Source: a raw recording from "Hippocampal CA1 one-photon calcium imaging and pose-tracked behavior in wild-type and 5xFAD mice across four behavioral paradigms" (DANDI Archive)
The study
A collection of 201 miniscope sessions from 47 mice in open fields and a contextual fear task, made for asking how CA1 cells represent place, movement, objects and context across days, genotypes and treatments.

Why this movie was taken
It records a 12-month-old male wild-type mouse, freely moving, on its first exposure to the fear-conditioning chamber, a week before any shock or injection in this task (its MK-801 group label applies later). Dorsal CA1 is seen through a GRIN lens; GCaMP6s brightens as calcium rises in active neurons. Left: fluorescence, fixed contrast. Right: local dF/F above each pixel's 30th percentile in the clip, diffuse background removed, black 0 to white +27.6%; field-wide changes show only on the left. Pixels 2.5 µm. The 178 frames, about 0.34 s apart, cover 59.43 s from 75 s into the session. Each averages 10 raw frames, so faster changes are blurred; rigid motion correction was applied, bleaching was not corrected. One-photon imaging has no optical sectioning. Behaviour was scored from a separate video: freezing at 0.0-1.1, 1.6-5.1, 18.6-19.8, 23.2-24.9 and 50.7-52.5 s; the body motion index is in 2 s bins. The clip was not chosen for its content.

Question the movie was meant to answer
Which parts of the CA1 field change in brightness, when, and does this relate to the mouse's movement or freezing?

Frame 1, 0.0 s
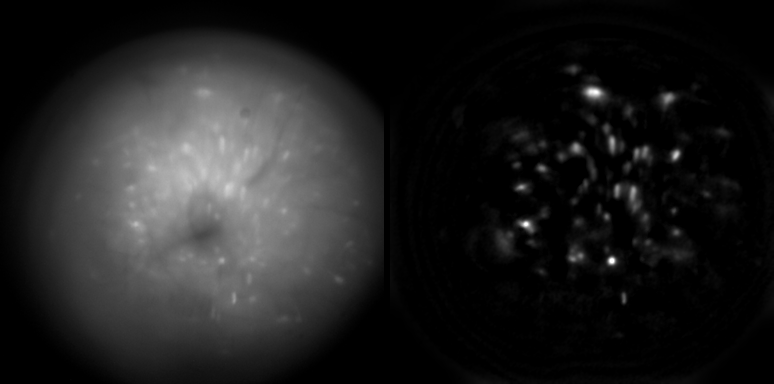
The pyramidal cells of dorsal CA1 form a dense sheet beneath the lens. They combine CA3 and entorhinal input with local inhibition, and in other recordings sparse, shifting subsets fire by place, movement or context. When a cell bursts, calcium enters through voltage-gated channels and GCaMP6s brightens within a fraction of a second, then fades over a second or more, so each spot reports recent firing rather than single spikes. Most compact spots are probably pyramidal somata, but the CAG promoter used here is not cell-type specific; in striatum it also labels astrocytes and oligodendrocytes [PMC9702554], so interneurons and glia may add to the light. This mouse is meeting the chamber for the first time, and no shock has been given in this task, so scored freezing here means immobility, perhaps vigilance or a pause in exploration, not a learned fear memory.

The mouse is scored as freezing now, yet the network is not silent: dozens of compact, soma-sized spots stand above their own baselines, a few strongly, including one round cell below the dark central area and a broader source at the edge of the active cluster on the opposite side. Some of this calcium probably remains from firing before the clip. Blood vessels probably make the dark branching streaks by absorbing light, while hazier patches probably come from out-of-focus cells and neuropil.

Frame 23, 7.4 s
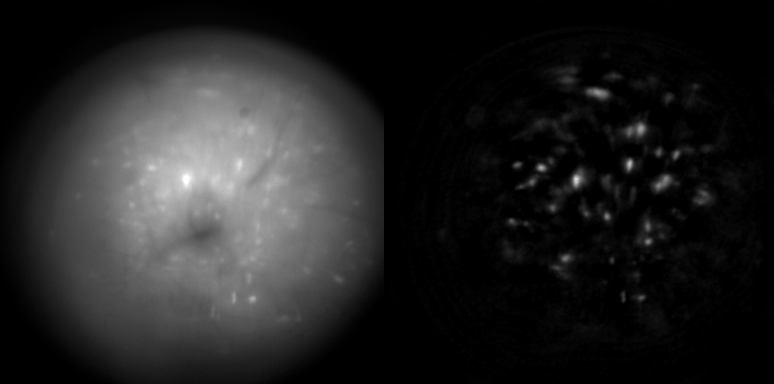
CA1 hands activity from one small group of cells to another while the mouse is immobile, and its diffuse glow then rises as the pause ends. The round cell below the dark area fades steadily. Cells on the near flank and beside the vessel brighten at 0.7-1.0 s, still in the first bout. Early in the second, from 1.7 to 2.4 s, several separated sources follow: first a compact cell on the lower far side, then a cluster and a single cell beside the dark area and a pair across it. A second burst in the near-flank cell and a far-side neighbour comes at 4.0-4.4 s. These cells then fade at different rates; by 7.4 s the compact cell has lost more than half its signal, while the cell beside the dark area stays bright and probably kept firing.

The whole field dims by about 7% during the bout, then brightens by about 14% from 4.7 to 7.4 s, as the motion index climbs from 24 to 715. Neuropil, deeper cells or astrocytes could carry that shared rise. The vessel-side cell fires again by 5.7 s, and an upper pair joins by 7.4 s.

Ripples could drive the bursts in the pause, but this is untested: in another CA1 study calcium events rose only after trains of ripples, not single ones [PMC6435325].

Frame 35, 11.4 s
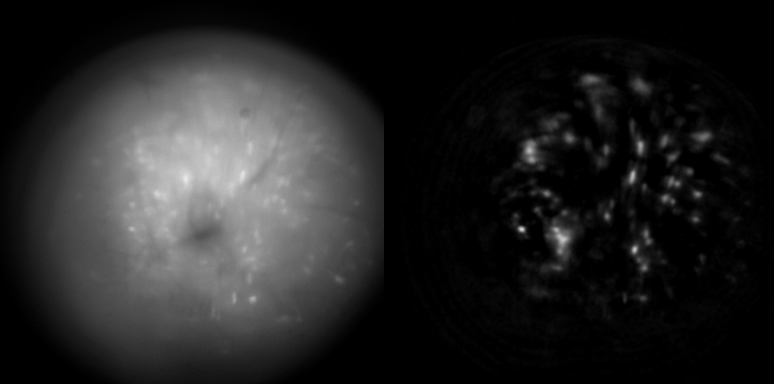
CA1 replaces most of its active group while the mouse moves vigorously, outside any scored freezing bout. The cell beside the dark area and the upper pair fade over about two to three seconds, consistent with their bursts ending and calcium being cleared. Meanwhile, a source on the far side of the dark area climbs from 8.1 s, peaks near 9.4 s and declines by 10.7 s. A compact cell on the near flank stands out from 10.7 s, and by 11.4 s a broad patch has brightened between it and the dark area. That patch is larger than one soma and barely distinct in the raw fluorescence, so it probably combines several cells with out-of-focus neuropil.

The diffuse raw light peaks near 8.7 s, while the motion index is high (715, then 515), and eases by about 6% as it falls to 346. This would fit a movement-linked signal shared by neuropil and cells. In contrast, individual spots come and go without all following that rise; few strong somatic bursts start in the most active seconds.

Such succession would fit place cells handing over along a path, but the mouse's position isn't shown. The tissue barely shifts sideways between frames, so displacement is an unlikely cause of the turnover; focus changes are harder to exclude.

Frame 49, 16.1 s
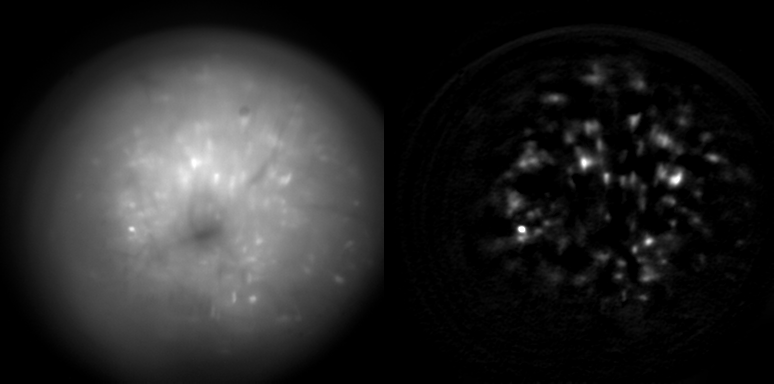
CA1 now shows two activity patterns at once: one cell stays on while others take turns around it, all outside scored freezing. The compact near-flank cell strengthens by 12.1 s and remains bright through 16.1 s. Its signal is also steady in the raw fluorescence, where it is not clipped, and it outlasts the usual decay from a single burst, so it probably keeps firing.

Meanwhile, the broad patch beside it fades over about two seconds, and a diffuse group farther up the same flank swells around 13-14 s, then weakens. Across the dark area, a cell beyond the vessel switches on between 14.4 and 15.4 s and persists; from 15.4 s another brightens just above the dark area.

The whole field dims slightly as the motion index drops from 346 to 135, then rises by about 7% from 13.8 to 16.1 s although the index stays low (165, then 133). Shared neuropil input therefore seems to grow without vigorous movement. The discrete onsets probably reflect firing, perhaps tied to place, which the movie can't show.

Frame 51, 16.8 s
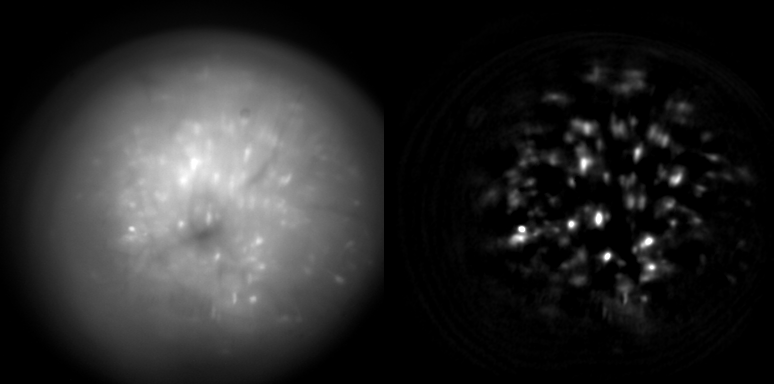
CA1 recruits a scattered group of cells almost together, about 1.8 s before the next scored freezing bout. By 16.5 s one compact cell just below the dark area is already bright, while another within its upper part and a third toward the near flank are only starting; by 16.8 s all three are strong. A neighbour of the persistent near-flank cell also lights up, and two cells on the far side, below the level of the dark area, strengthen, the first of them already rising at 16.1 s. The cell beyond the vessel dims, so this is not a uniform rise.

The new cells are also distinct in the raw fluorescence, and their staggered onsets favour firing; the tissue does not shift sideways with them.

The diffuse raw light climbs alongside, to its highest level so far, although the body motion index is modest (133). Shared CA3 drive or a brief drop in inhibition could recruit separated cells and excite the neuropil this quickly. A ripple or place-related input is possible, but neither is measured, and these onsets occur outside freezing.

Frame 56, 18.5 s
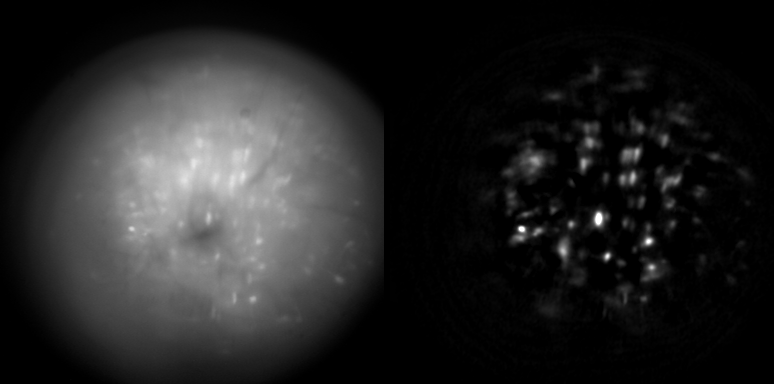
CA1's briefly recruited group breaks up before the freezing bout scored from 18.6 s, with each cell following its own time course. The small cell between the persistent near-flank cell and the dark area fades fastest, losing about half its signal by 18.5 s. The cell below the dark area and the two far-side cells dim more gradually, as expected when firing slows and calcium is cleared. The cell in the upper dark area stays at display saturation, but its raw signal peaks at 17.5 s and falls by about a quarter by 18.5 s, so it probably fired longer than the others and then slowed. A single brief shared input therefore cannot easily explain the whole group.

Other sources take over: two neighbouring clusters beside the vessel brighten from 17.1-17.5 s, also in the raw fluorescence. A hazy upper near-flank patch builds over about a second, probably from deeper cells and neuropil, and an elongated source below that flank rises from 17.8 s.

The whole field dims by about 8% from 16.8 s as the motion index falls from 133 toward 80. The network's shared drive therefore seems to ebb before immobility is scored, while single cells continue to switch on.

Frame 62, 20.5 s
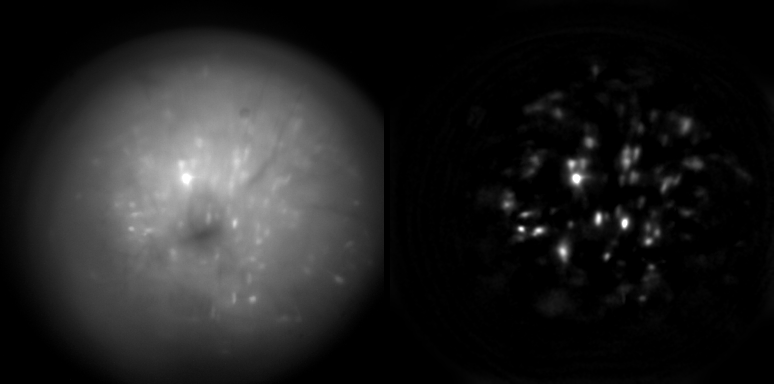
CA1 recruits new cells both during this freezing bout and as it ends, so immobility does not quiet the network. A compact cell on the far side of the dark area, inconspicuous at 18.5 s, is bright by 18.8 s and remains strong through 20.5 s. That fast onset fits a burst, and the plateau suggests further firing, though slow GCaMP6s decay contributes.

A second group forms above the dark area. One source there has been fading since before the bout; a new neighbour on its near-flank side brightens by 19.5 s, then the compact cell just below them climbs over about a second to become the brightest spot in the raw fluorescence. Its rise continues after freezing ends at 19.8 s, consistent with calcium accumulating over repeated spikes. Scattered light probably forms its halo, but the new neighbour brightened first, so it is probably active too.

Meanwhile the hazy near-flank patch fades, the upper dark-area cell dims, and the whole field loses about 8% of its light by 20.5 s. The motion index stays low (80, then 76), so strong somatic bursts coexist with a falling diffuse signal. Ripples could contribute, but one bout cannot show it.

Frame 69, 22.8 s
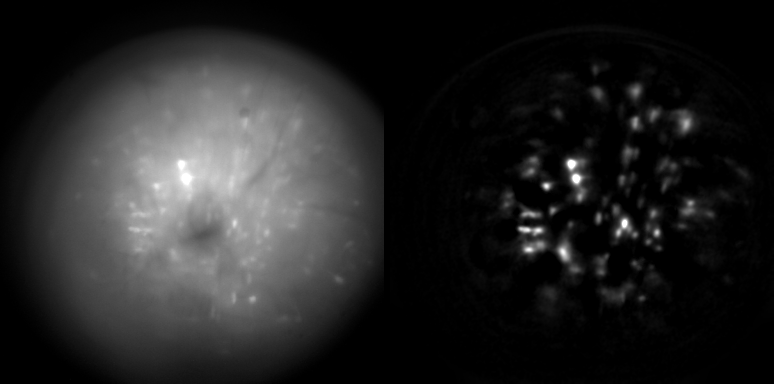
CA1 extends activity around the cell that became brightest as freezing ended, still outside scored immobility. Its near-flank-side upper neighbour, active since 19.5 s, surges again from 20.8 s and saturates the display by 21.2 s. It is now a separate bright soma in the raw fluorescence, which confirms that its signal is not just scattered light. The lower cell stays bright, so both probably keep firing, though slow GCaMP6s decay contributes. A small cell toward the near flank follows, faint at 21.2 s and clear by 21.8 s, as a source lights up just below the bright cell across the dark area. Meanwhile the upper dark-area cell fades steadily, as expected when calcium is cleared. These staggered onsets suggest successive recruitment rather than one synchronous burst.

From 22.5 to 22.8 s several near-flank sources and others at the top of the field brighten within about half a second, just before freezing scored from 23.2 s. Their streaked outlines are probably lens distortion of neighbouring cells, because the tissue does not shift sideways. The diffuse light rises by about 10% from 20.8 s as the motion index goes from 76 to 174, so shared input may have returned with slight movement.

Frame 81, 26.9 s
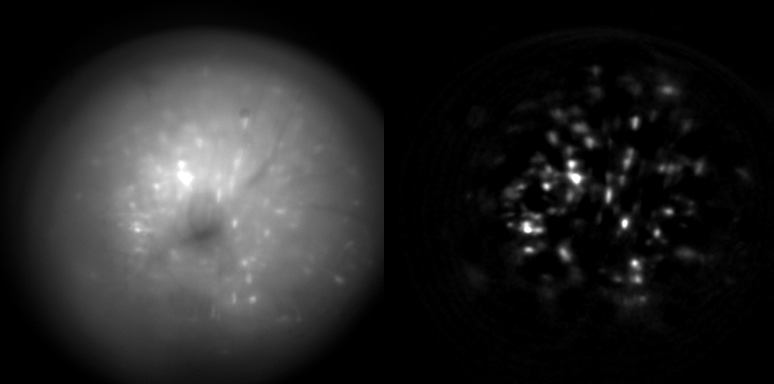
CA1 adds a few strong cells during this freezing bout, then recruits a larger group after it ends. On the near flank, a compact cell emerges among the parallel streaks by 24.2 s and reaches display saturation by 24.5 s, while a far-side cell brightens from 23.8 to 24.8 s. The far-side cell then fades over about two seconds, as expected once firing slows. The near-flank cell holds longer and has only begun to shrink by 26.9 s, so it probably kept firing. At the top, one source dims through the pause, but another dims and then brightens again by 24.8 s, before freezing ends, so input there does not simply stop. The streaks persist within scored freezing, which fits closely packed cells and lens distortion.

The whole field dims by about 5% during the bout. After it ends at 24.9 s, the field brightens again by about 8% as the motion index rises from 177 to 385. A cell above the bright pair appears by 26.2 s, joined by several neighbours, sources beside the vessel and a pair below the dark area by 26.9 s. The bright pair's upper cell dims while its lower one stays bright. The shared rise is compatible with neuropil driven during renewed movement, alongside somatic firing.

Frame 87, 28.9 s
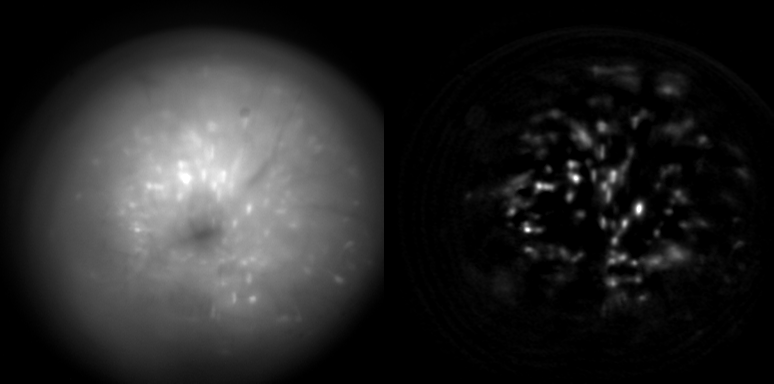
CA1 lets much of the group recruited after freezing fade and brings in a new cell across the dark area, still outside scored immobility. The sources above the bright pair dim over about a second, and the pair's lower cell weakens more slowly, as expected when firing slows and calcium is cleared. At the dark area's far edge, one cell declines gradually while an inner neighbour appears by 27.5 s and then fades, consistent with a short burst. A separate cell just above and outside them emerges at 28.5 s and is strong by 28.9 s. It stands out in the raw fluorescence while the older cell remains visible beside it, so firing explains it better than displacement does.

Hazy patches also grow on both flanks, perhaps from deeper cells and neuropil, and the pair below the dark area gains companions alongside while branching streaks follow the vessel. The tissue shows no matching sideways shift, so new sources or a focus change are likelier than movement. The diffuse light stays high although the motion index has fallen from 385 to 162, as if the shared signal outlasts the movement by a second or two. A new place input could drive the handover, but position isn't shown.

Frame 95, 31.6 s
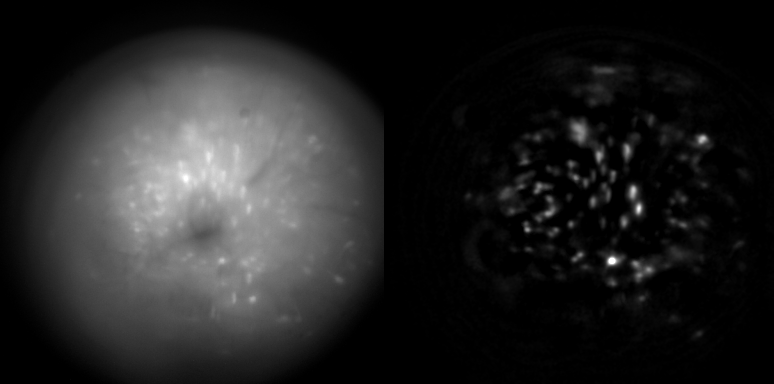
CA1 first recruits several cells above the dark area, then moves its strongest activity to a cell just below it, all outside scored freezing. Around 29.2 s a cluster above the dark area brightens within one or two frames, then fades over the next two seconds. The cell below rises out of a dim cluster at 29.2 s, nears display saturation by 30.6 s and stays there through 31.6 s, with a raw signal that also holds steady, longer than one short burst would suggest. The far-edge cell, recruited at 28.9 s, fades until about 30.2 s, then brightens again at 30.6 s as a neighbour just above it switches on. Both are distinct in the raw fluorescence, so a second burst with a newly recruited partner is likely, perhaps through shared place input.

An outer cell beyond the vessel is on by 29.2 s and persists, while the lower cell of the earlier bright pair fades. The diffuse raw light holds near its peak until about 30 s and then falls by about 6%, while the motion index stays low (162, then 135); shared neuropil input probably wanes after the earlier movement. Many small near-flank sources separate as that haze thins, and the growing upper patch is probably out-of-focus cells.

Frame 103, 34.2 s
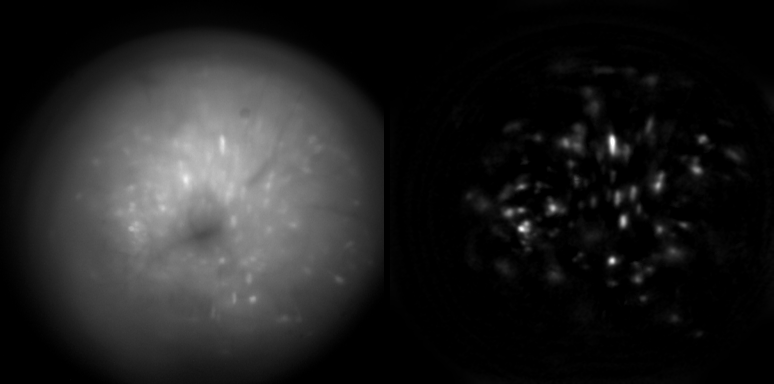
CA1 lets the group at the dark area's far edge fade and recruits a new, more scattered set as the mouse grows still, though no freezing is scored. The far-edge pair weakens over about a second, while the cell just inside and below it brightens by 31.9 s and persists through 34.2 s, so these neighbours don't share one time course. The cell below the dark area leaves saturation and dims gradually over about two seconds, consistent with its firing slowing and calcium being cleared.

The sharpest onset comes above the dark area, where one cell goes from weak at 33.2 s to display saturation by 33.9 s. It also stands out in the raw fluorescence while its neighbours do not rise with it, so a strong burst is more likely than refocusing; its elongated outline, shared by nearby cells, is probably optical. Near-flank cells strengthen from 32.2-32.6 s, and two far-side sources join by 33.9-34.2 s.

The broad raw glow falls by about 6% meanwhile as the motion index drops from 135 to 47, consistent with less shared neuropil input. A single cell can therefore burst strongly while the diffuse signal and movement are both low. New place input could drive the handover, but position isn't shown.

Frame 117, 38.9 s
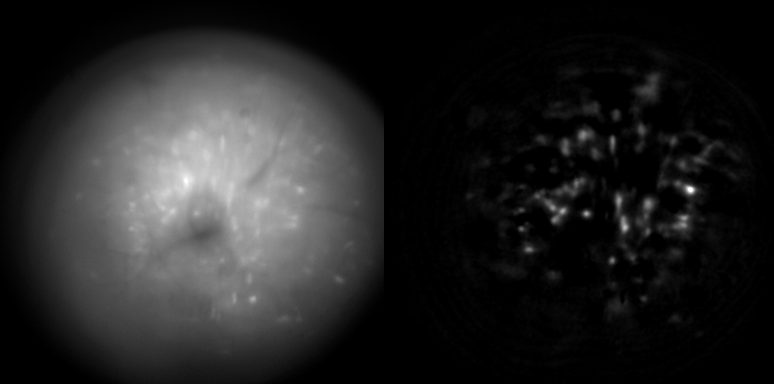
CA1 lets most of its earlier group run down while the mouse is nearly still, with a small re-activation on the way, then recruits a new set as it starts moving. The elongated cell above the dark area stays near saturation until 34.9 s, then dims gradually through 38.9 s. The cell below the dark area brightens again at 34.9-35.3 s before it too decays, and two cells between the near flank and the dark area switch on over the same second, the inner one within the dark area's upper part. The later slow loss fits tapering firing and calcium clearance. A hazy lower far-side patch swells around 35.9 s and wanes, probably from deeper cells or neuropil.

By 38.3 s the compact cell in the upper dark area is bright again and a far-side cell has joined it, both also distinct in the raw fluorescence; by 38.9 s the first dims slightly while the second nears saturation. Their diverging courses favour firing over displacement.

The whole field brightens by about 11% from 36.3 to 38.9 s as the motion index climbs from 58 to 141 and then 376. That fits a diffuse signal, from neuropil, deeper cells or astrocytes, that rises with movement. Near-flank spots merge into a mesh as this haze grows.

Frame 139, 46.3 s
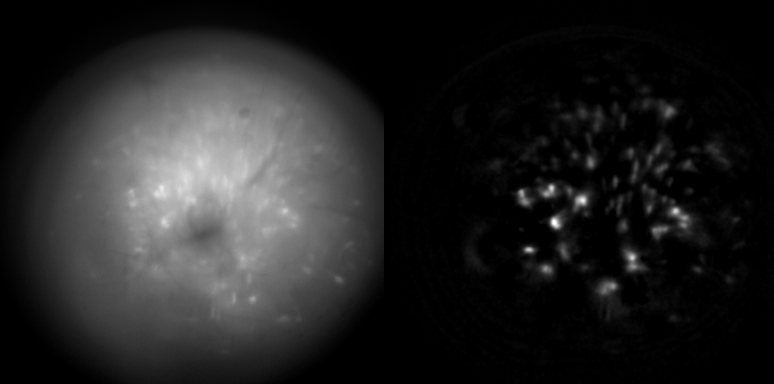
CA1 shifts its strongest activity from the far side to the near flank through staggered bursts, all outside scored freezing. The far-side cell that was near saturation dims from 40.3 s and is weak by 42.6 s. A larger source beside the dark area peaks near 39.3 s, brightens again at 42.0 s and is nearly gone by 44 s. It is probably several cells or an out-of-focus one. A far-side source below it joins at 41.0-41.6 s and persists.

On the near flank, one cell nears saturation at 43.7-44.0 s, dims at 45.0 s and is bright again by 45.7-46.3 s in the same place, suggesting a second burst. A cluster above it is strongest near 44-45 s; by 46.3 s an outer neighbour and a source at the upper edge of the dark area have joined. The main near-flank sources also stand out in the raw fluorescence, which supports firing.

The diffuse raw light rises in two waves, near 40 s and 43 s, the second while the motion index reaches 580, and falls by about 9% by 45 s as the index drops to 110. The near-flank handover therefore continues as movement subsides, so the somata do not simply follow the shared signal. Radially stretched spots are probably lens distortion; changing place input is possible, but position isn't shown.

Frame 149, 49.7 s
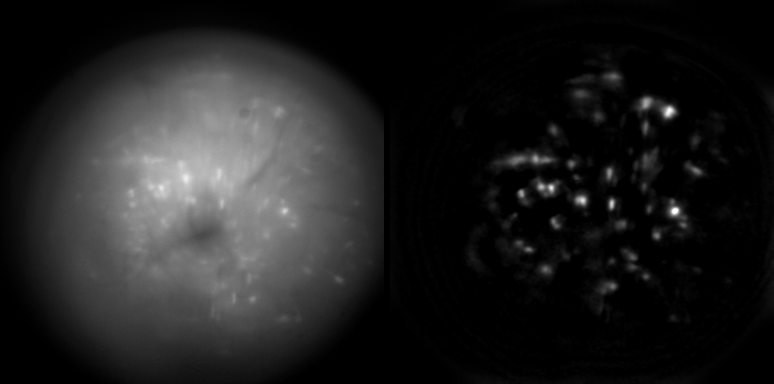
CA1 recruits several widely separated cells almost together, then adds others in turn, all while the mouse is barely moving and before the freezing bout scored from 50.7 s. Between 46.3 and 47.0 s a cell above the vessel's outer end, two far-side cells and one at the far edge of the dark area brighten, the first two to saturation. They then diverge: the dark-area cell and the lower far-side cell lose about a third to a half of their signal in little more than a second, while the two saturated cells stay bright through 49.7 s, so they probably kept firing. A shared input could start the group, but not set how long each cell fires.

A second onset follows just above the dark area, where one cell is strong by 48.4-48.7 s and its upper neighbour by 49.0 s. The bright near-flank cell meanwhile dims.

From 48.0 s a long band also grows on the upper near flank, visible in the raw fluorescence too. It is much longer than a soma, so active processes or out-of-focus cells could explain it.

The motion index is low (75, then 56) and the whole field dims by about 9%. These near-synchronous onsets therefore do not need movement or a rise in the diffuse signal; a ripple or a brief loss of inhibition is possible but untested.

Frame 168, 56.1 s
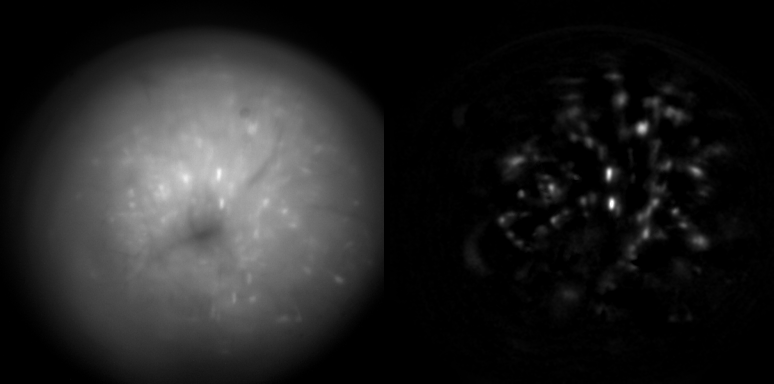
CA1 restarts firing in two neighbouring cells above the dark area, both within the freezing bout. Both were fading at 50.7 s. The upper cell brightens at 51.0 s and saturates the display by 51.4 s, as a far-side cell also brightens. The lower cell follows at 52.0 s and is near saturation by 52.4 s, just before freezing ends. Both are distinct in the raw fluorescence, so strong bursts are likely. Their order is the reverse of their previous onset, which argues against a fixed firing sequence. The upper cell then declines gradually, consistent with calcium clearance. The lower one dips and brightens again at 54.1-54.4 s, after freezing, and stays bright through 56.1 s, probably through continued spiking.

The near-flank group and the older far-side cells fade, and a source near the vessel's outer end emerges by 55.1 s. A branching, beaded track on the far side and small near-flank beads appear; they could be neurites or sources along vessel edges, and the tissue shows no sideways shift, though a focus change is possible.

The whole field stays dim through the bout, then brightens by about 7% from 53.4 to 56.1 s as the motion index rises from 85 to 309 and 481. Somatic bursts in the pause thus come while the diffuse signal is low. Ripples could drive them, but none are measured.

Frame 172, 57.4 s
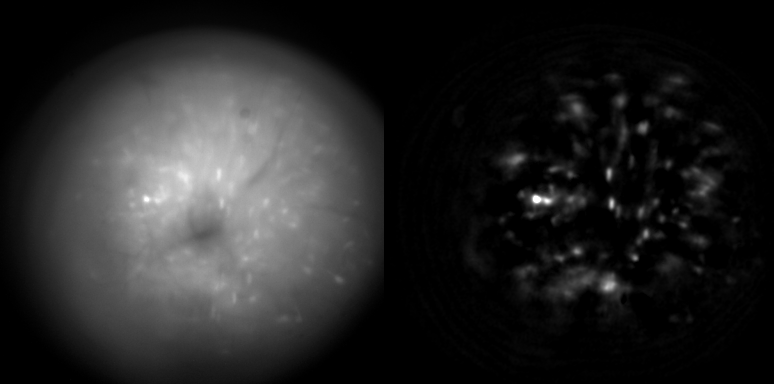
CA1 switches on a near-flank pair of cells within about a second, well after the last scored freezing ended at 52.5 s and while the mouse is moving (motion index 481). The outer cell is faint at 56.4 s, strong by 56.7 s and saturated by 57.1-57.4 s, with its inner neighbour rising alongside. The outer cell is now the brightest spot in the raw fluorescence, so a strong burst is likely; scattered light may add to its neighbour.

Below the dark area, a source peaks near 56.4-56.7 s and then weakens, while a lower one keeps climbing through 57.4 s. A hazy band spreads beside it, probably from deeper cells or neuropil. These different time courses suggest staggered recruitment. The two cells above the dark area shrink gradually, as expected when firing slows and calcium is cleared.

The diffuse raw light continues to rise, by about 5% from 56.1 to 57.4 s, in keeping with a shared signal that grows during movement. The far-side beaded track breaks up, so whatever lit it was brief or has left focus. Changing place or movement input could drive the handover, but position isn't shown.

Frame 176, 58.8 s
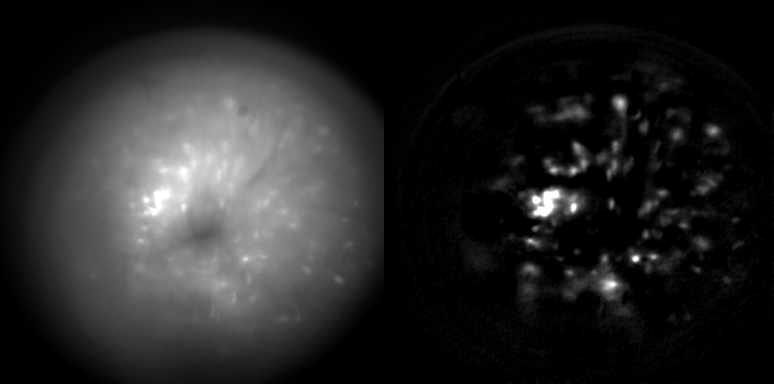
CA1 builds its most concentrated local activation so far on the near flank, more than five seconds after the last scored freezing and while the mouse is moving (motion index 481, then 385). The pair that fired at 57.1 s stays saturated while neighbours join in steps: a cell closer to the dark area by 57.8-58.1 s, sources just below the pair by 58.4 s, then the gaps between them by 58.8 s. The outer cell keeps its position and the tissue does not shift sideways, so successive recruitment fits better than displacement. The cluster is so bright that it begins to clip even in the raw fluorescence, and scattered light and neuropil probably help fuse the somata. An arc of sources above grows alongside.

Across the field, a compact far-side cell jumps from faint to strong between 57.4 and 57.8 s, nears saturation by 58.1 s and stays bright, suggesting a burst with continued firing. The two cells above the dark area continue to weaken. The whole-field light hardly changes over this second and a half, so the cluster is local rather than part of a general rise. Locally shared excitation or a drop in inhibition could explain it; place input remains untested.

